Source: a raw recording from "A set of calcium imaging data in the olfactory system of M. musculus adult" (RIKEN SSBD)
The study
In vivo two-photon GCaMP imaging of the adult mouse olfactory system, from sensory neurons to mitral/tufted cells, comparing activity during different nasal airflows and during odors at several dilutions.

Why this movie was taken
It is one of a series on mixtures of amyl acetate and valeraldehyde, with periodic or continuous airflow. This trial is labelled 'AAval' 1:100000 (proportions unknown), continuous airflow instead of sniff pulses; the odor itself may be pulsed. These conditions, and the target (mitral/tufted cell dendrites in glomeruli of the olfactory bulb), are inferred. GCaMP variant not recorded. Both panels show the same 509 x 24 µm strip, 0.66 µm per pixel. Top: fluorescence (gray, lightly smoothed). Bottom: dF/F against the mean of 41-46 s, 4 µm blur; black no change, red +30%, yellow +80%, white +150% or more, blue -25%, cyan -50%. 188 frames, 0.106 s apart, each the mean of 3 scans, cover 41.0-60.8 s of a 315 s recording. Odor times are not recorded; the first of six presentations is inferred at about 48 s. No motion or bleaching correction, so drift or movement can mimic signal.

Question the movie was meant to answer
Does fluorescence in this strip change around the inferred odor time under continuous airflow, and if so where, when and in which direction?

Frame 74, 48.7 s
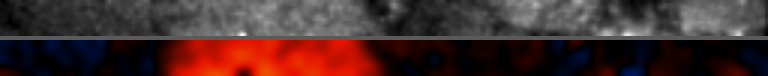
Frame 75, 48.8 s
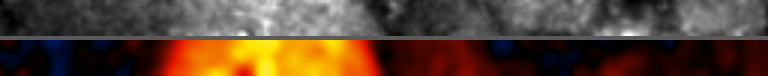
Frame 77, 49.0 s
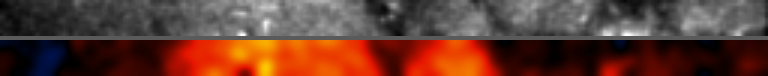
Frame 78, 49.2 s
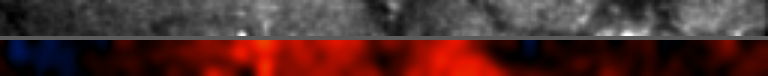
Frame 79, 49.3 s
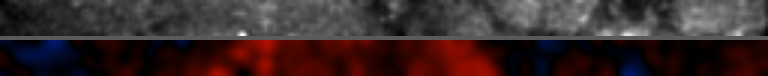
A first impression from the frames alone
Odor-period excitation comes in rhythmic volleys although the airflow is continuous and no rhythm precedes it. Frames: the territory switches on at 48.7 s, falls to about 5-10% by 49.3 s, fires again at 49.4 s (about 0.64 s later) and stops falling at 49.9-50.0 s, when a third volley would be due. At 50.0 s the half nearer the gap gains a few percent. No comparable rhythm is seen from 41 to 48.6 s. The summary reports similar spacing in a second continuous trial and a clearer third rise in the periodic trial. Established: sniffing normally paces bulb input. Inference: odor seems to reveal a pacing that clean steady air does not, through pulsed delivery, residual nasal or retronasal breathing, or a circuit rhythm started by odor onset. If delivery was truly steady, the circuit explanation would be notable.

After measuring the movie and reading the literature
Odor under steady air evokes two sharp bursts
When odor reaches a mouse nose in a supposedly steady air stream, two smell-processing units of the brain light up in two sharp bursts about 0.63 seconds apart, the same spacing as with artificial sniffs, so the odor itself was most simply arriving in puffs.

What cannot be tested comes first: no odor, valve or breathing trace exists, and only the first of six presentations is in each movie. The cause of the bursts is therefore inferred.

Glomeruli are the units of the olfactory bulb where sensory axons meet mitral/tufted cells. Sniffing normally chops odor input into bursts. The first reader saw bursts in a trial labelled as continuous airflow.

The bursts are real, in 2 of 2 continuous trials. In the main movie territory 1 rises to 155%, falls to 23% and rises to 228%, against a baseline SD of 3.7%. The trough appears in 24 of 24 column bins with negligible shift. The second trial gives 142% and 109%. Territory 2 does the same in both. The trough is higher than first stated, the gain near the gap is within noise, and the third rise is weak: a tail 20-42% above an ad hoc decay template in the main movie and a 21% bump in the other trial. 'Rhythmic' thus rests on two strong bursts per trial.

The most useful comparison is the interval. Half-rise to half-rise it is 0.632 and 0.644 s under continuous air and 0.632 s under artificial sniffs. Such agreement points to the apparatus more than to a brain rhythm. It is not perfect: the sniff air rhythm itself is 0.597 s, and peak intervals are 0.66-0.67 s.

Could imperfectly steady air explain it? The most air-sensitive territory swings about 46% with artificial sniffs but only 2.5-5% under continuous air. An injection test makes pulsation above roughly 10-20% of a sniff unlikely, but not weaker or odor-dependent gating. Slow pre-odor fluctuations are indistinguishable from correlated noise, so 'no rhythm precedes it' becomes 'none detectable'.

The nearest opened paper found that odor in continuous nasal flow gives only a tonic component in anesthetized rats (PMC3398873); clean continuous flow gave no slow rhythm (PMC3027679). Mitral/tufted calcium follows odor concentration (PMC8127944). Pulsed odor in steady air explains the bursts with known biology, and the record warns of it. I put it at about 70%, residual breathing at 12%, ON/OFF or turbulence at 10%, a circuit rhythm at 5% and artefact at 3%.

The source is probably Iwata et al. 2017, not available here; a later paper says its odor phase shifts were lost without mechanical stimuli. Whether it plots these bursts is unverified. The decisive check is an odor-detector trace aligned to all six presentations. Overall: a solid signal, most likely ordinary stimulus-following.

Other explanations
1. Residual nasal or retronasal breathing or small flow pulsation gating odor (about 12%). For: weak, non-significant 1.25-1.43 Hz fluctuations. Against: the far-left territory follows periodic air by about 46% but shows 2.5-4% at 1.55-1.8 Hz and about 5% at 1.2-1.5 Hz. Injecting 10% of the periodic rhythm moved the weighted amplitude from 2.4 to 4.2 (main) and only to 3.2 (second trial); 20% moved it to 6.5 and 5.2. Pulsation above roughly 10-20% is therefore unlikely; weaker, slower or odor-only gating is not excluded.
2. ON plus OFF transient, or valve/plume turbulence (about 10%). For: only two strong volleys. Against: third inflection in both trials; nearly equal interval to the periodic trial. Fixed odor duration could still give equal intervals.
3. Bulbar or central rhythm started by odor onset (about 5%). For: no detectable clean-air rhythm; larger second volley in main. Against: interval equals that under imposed sniffing within about 0.01 s; continuous-flow rat data are tonic; second volley is smaller in the other trial.
4. Motion, scan or display artefact (about 3%). Against: territory-restricted, uniform, repeated, no shift.

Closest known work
Nearest opened: PMC3398873 (passages). Same: odor through artificial nasal flow, rhythmic versus continuous. Differs: rats, voltage dye and LFP; continuous flow gave only a tonic component. What is left as new: only that mouse mitral/tufted signals show two volleys in trials labelled continuous, which is unsurprising if odor was pulsed.
PMC3027679 (passages): continuous clean flow in rats never induced a slow rhythm; same as the clean-air baseline here, but LFP without odor.
PMC8127944 (passages): glomerular mitral/tufted calcium follows changing odor concentration; same principle, natural plumes in awake sniffing mice.
PMC7378796 (passages): sniff-locking of sensory and projection neurons; differs, breathing-driven.
PMC8578712 (passages): artificial-inhalation-linked transients; no continuous-flow arm in the passages read.
PMC12506969 (passages): second-hand account of Iwata et al.
PMC6596515: could not be opened. PMC13330860: abstract opening only, human bulb theta pacing, a lead.

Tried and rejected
Motion, duplicates, saturation and display scaling as causes. Could processing have made it? Averaging 3 scans to 0.106 s can alias fast breathing or heartbeat, but such aliasing would also be present before odor and cannot produce a 150-230% change confined to territories; the averaging limits timing. dF/F without offset subtraction changes amplitudes, not timing. The excerpt (20 of 315 s, first of six presentations, a 24 um strip) does limit generality.
Pre-odor rhythm: a check suggested 1.35 Hz peaks; surrogates did not support them, and the air-sensitive map correlated 0.5-0.7 at unrelated frequencies too.
Measurements against my reading: air period 0.597 s is not the 0.63 s interval; peak intervals 0.66-0.67 s; third volley weak; the territory 2 lag differs between trials (0.15, 0.20, periodic 0.13 s); an automated trough score of 0.0 SD for territory 2 in the second continuous trial arose because my second-peak window began on the first peak's shoulder: its values are 136, 32, 100%.
File 22 was refused.

